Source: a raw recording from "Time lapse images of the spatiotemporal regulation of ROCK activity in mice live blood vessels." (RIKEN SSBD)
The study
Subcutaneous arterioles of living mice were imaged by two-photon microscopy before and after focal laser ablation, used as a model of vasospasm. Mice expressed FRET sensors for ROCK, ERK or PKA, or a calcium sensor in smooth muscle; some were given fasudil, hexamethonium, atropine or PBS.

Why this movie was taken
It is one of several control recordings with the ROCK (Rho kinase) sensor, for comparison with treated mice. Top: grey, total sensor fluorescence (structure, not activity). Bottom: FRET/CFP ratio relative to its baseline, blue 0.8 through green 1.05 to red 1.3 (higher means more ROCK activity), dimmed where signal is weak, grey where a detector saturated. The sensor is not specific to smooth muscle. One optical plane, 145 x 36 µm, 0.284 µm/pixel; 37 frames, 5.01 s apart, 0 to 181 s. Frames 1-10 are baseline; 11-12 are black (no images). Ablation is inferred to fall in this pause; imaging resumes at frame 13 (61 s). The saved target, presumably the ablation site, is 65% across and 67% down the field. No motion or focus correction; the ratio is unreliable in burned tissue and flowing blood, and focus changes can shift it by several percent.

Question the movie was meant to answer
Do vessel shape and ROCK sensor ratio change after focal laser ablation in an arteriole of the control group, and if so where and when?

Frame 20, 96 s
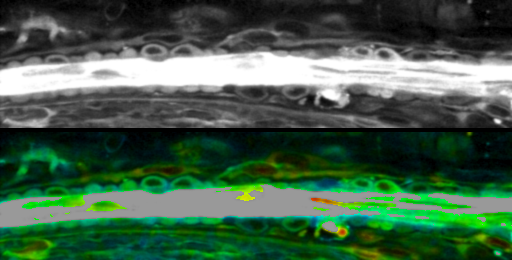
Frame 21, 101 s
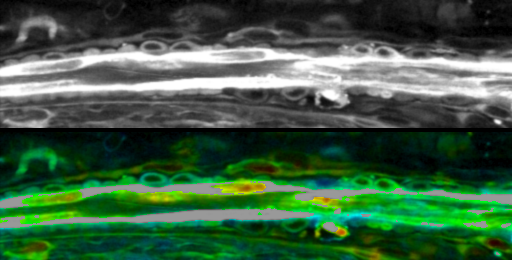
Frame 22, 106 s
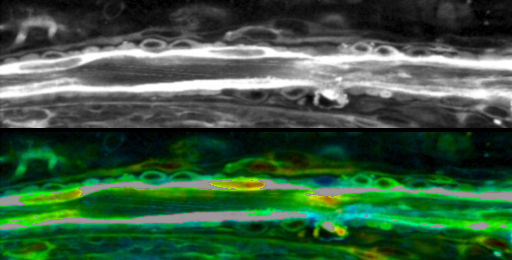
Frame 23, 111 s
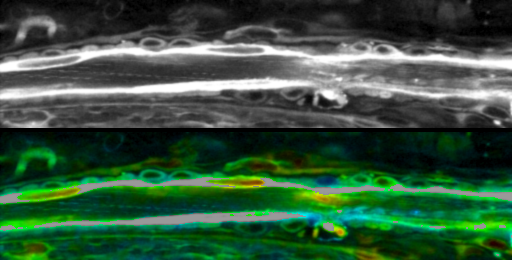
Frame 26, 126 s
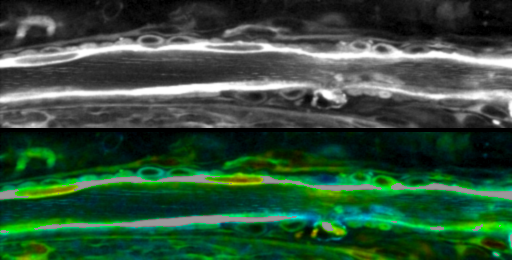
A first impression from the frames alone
Order of reopening and placement of the deposit suggest opposite flow directions. Seen: reopening goes from beyond the wound to the middle of the left segment and then to the far left end. The pale deposit lies at the wound and trails along the lower wall beyond it at 126-141 s, and the final tuft leans the same way, away from the left segment. Inference: if deposits trail downstream, flow runs from left to beyond the wound, and the vessel reopened from downstream to upstream. Forced opening by upstream pressure would not predict that order simply. Back-filling from a side branch, relaxation starting near the wound, or weaker contraction in damaged muscle could explain it. If flow runs the other way, the opening order is natural but the deposit placement needs another cause. The notes leave flow direction open and do not discuss this conflict.

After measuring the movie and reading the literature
Blood probably runs rightward; backward reopening not shown
In one laser-hit arteriole that closed and reopened, most of the visible channel cleared between two pictures 5 s apart and blood-cell streaks in 15 of 15 later frames suggest left-to-right flow, so the slower widening of the far-left end need not mean that the vessel reopened backwards.

What could not be tested comes first: the slow-scan direction is not recorded, baseline streaks in this movie are unreadable, and there is one plane and one reopening event. Flow direction is therefore inferred.

The first reader saw a conflict: debris seemed to trail to the right of the wound, implying left-to-right flow, yet the vessel seemed to reopen from right to left.

The deposit is real and lopsided. In frames 22-30 pale clumps sit at the wound and along the lower wall to its right; at frame 26 excess brightness is +48 right against +18 left.

Flow was approached through scan distortion: a cell moving during a raster scan is displaced on each successive line. In the left lumen, streaks descend to the right in 15 of 15 frames from frame 23, beyond a row-shuffled null; static tissue is biased the opposite way. With top-to-bottom scanning, blood moves right. One sister supports that convention: its baseline streaks tilt the same way in 9 of 10 frames and a loose mass moves right between frames, though constriction might have pushed it. Against this, 191128_6c scores negative after ablation (0 of 11), PBS_03 does so in a window that includes wall, and the sister's mass lies upstream of its wound, so deposit position is a poor flow gauge.

The reopening order is weaker still. The saturated core thins first beyond the wound (frames 19-20), but by half-drop the mid-left is first (20.8), then beyond the wound (21.1-21.5), then the wound's left flank and far left (about 22). Everything falls within about 7 s. Saturation, the 5 s interval, a tissue shift of 1-2 pixels and grazing of the wall on the right could produce the 'beyond first' part. The dotted look of the streaks may come from line averaging, which would not reverse their tilt; an image flip would. Only the far-left lag is supported without conflict.

That lag does not require backward filling. At frame 21 the far left is a narrow continuous lumen, and down-right streaks are visible by eye at frames 21-22, before it has widened, although the frame 22 score is nearly even. Forward blood entering through a still-toned segment into a relaxed one fits; the cause of the uneven tone is untested.

None of five opened sisters shows a clear downstream-first sequence. The nearest opened paper, PMC10771506, covers flow-shaped clots after arteriolar laser injury. The source paper was not found.

Verdict: left-to-right flow is likely (about 0.8), and downstream-to-upstream reopening is not established (about 0.1).

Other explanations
1. True upstream-travelling relaxation from at or beyond the wound. For: core thinning starts beyond the wound by frames 19-20 and the far left is last. Against: mid-left half-drop precedes beyond-wound, and the wound's left flank is late (21.95). About 0.12.
2. Back-filling from a side branch. For: any phase before frame 21 is unseen, and frames 21-22 are judged by eye only. Against: down-right streaks there and in 15/15 frames from 23 on. About 0.08.
3. Plane, focus or saturation making the order. For: tissue shifts 1-2 px per frame during frames 20-23, the right side is grazed at baseline, the core saturates. Against: the far left is visibly narrower at frames 21-22. Probably explains much of 'beyond the wound first'; about 0.15 for the far-left lag as well.
4. Flow right to left. Needs bottom-to-top scanning or a flipped image, and a deposit on the upstream side, which does occur in 200115_3b. About 0.2; it overlaps with the others because it concerns direction only.
5. Weaker contraction in injured muscle: compatible with the early slits beyond the wound; not tested.

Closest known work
Nearest opened: PMC10771506 (passages): laser-injured mouse cremaster arterioles, where clots deform, fragment and embolise under flow. Same: focal laser wound and flow-shaped deposit. Different: no spasm-reopening order in the passages read. What is left as new is only the order of reopening relative to flow, which is not established here.
PMC6610068 (opened, passages): displacement of blood cells between successive scan lines gives velocity and depends on scan direction. Same principle; different in using line scans of brain vessels.
PMC4188025 (opened, passages): sensor-mouse ear arterioles; the searched passages have no wound or reopening.
PMC11406265 (abstract opening only): capillary laser injury constricts upstream vessels; different vessels and process.
PMC7481125, PMC7935492 (abstracts only): dilation travelling upstream in brain vessels; resembles the retrograde reading but is stimulus-evoked.

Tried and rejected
Line-to-line correlation with wide smoothing favoured negative shifts because it followed the sloping wall; replaced by x-high-passed, lumen-masked versions. In a check a few single late frames favoured the left (for example 34, 0.10 against 0.08). Single-pixel channel minimum picked up dark gaps and nuclei; replaced by means and core fractions.
Sister streaks after ablation were mixed or negative in whole-channel windows (200115_3b 9/25 positive, fasudil 8/25, PBS_03 3/25, 191229_1a 12/25); these include wall and deposit and are not used for direction. Baselines: PBS_03 slightly positive (0.04, 10/10, null SD 0.03) and 191128_6c null (0.02, 13/20); fasudil 5/10.
191229_1a changed plane after ablation. Speed not given: line time and averaging unknown.

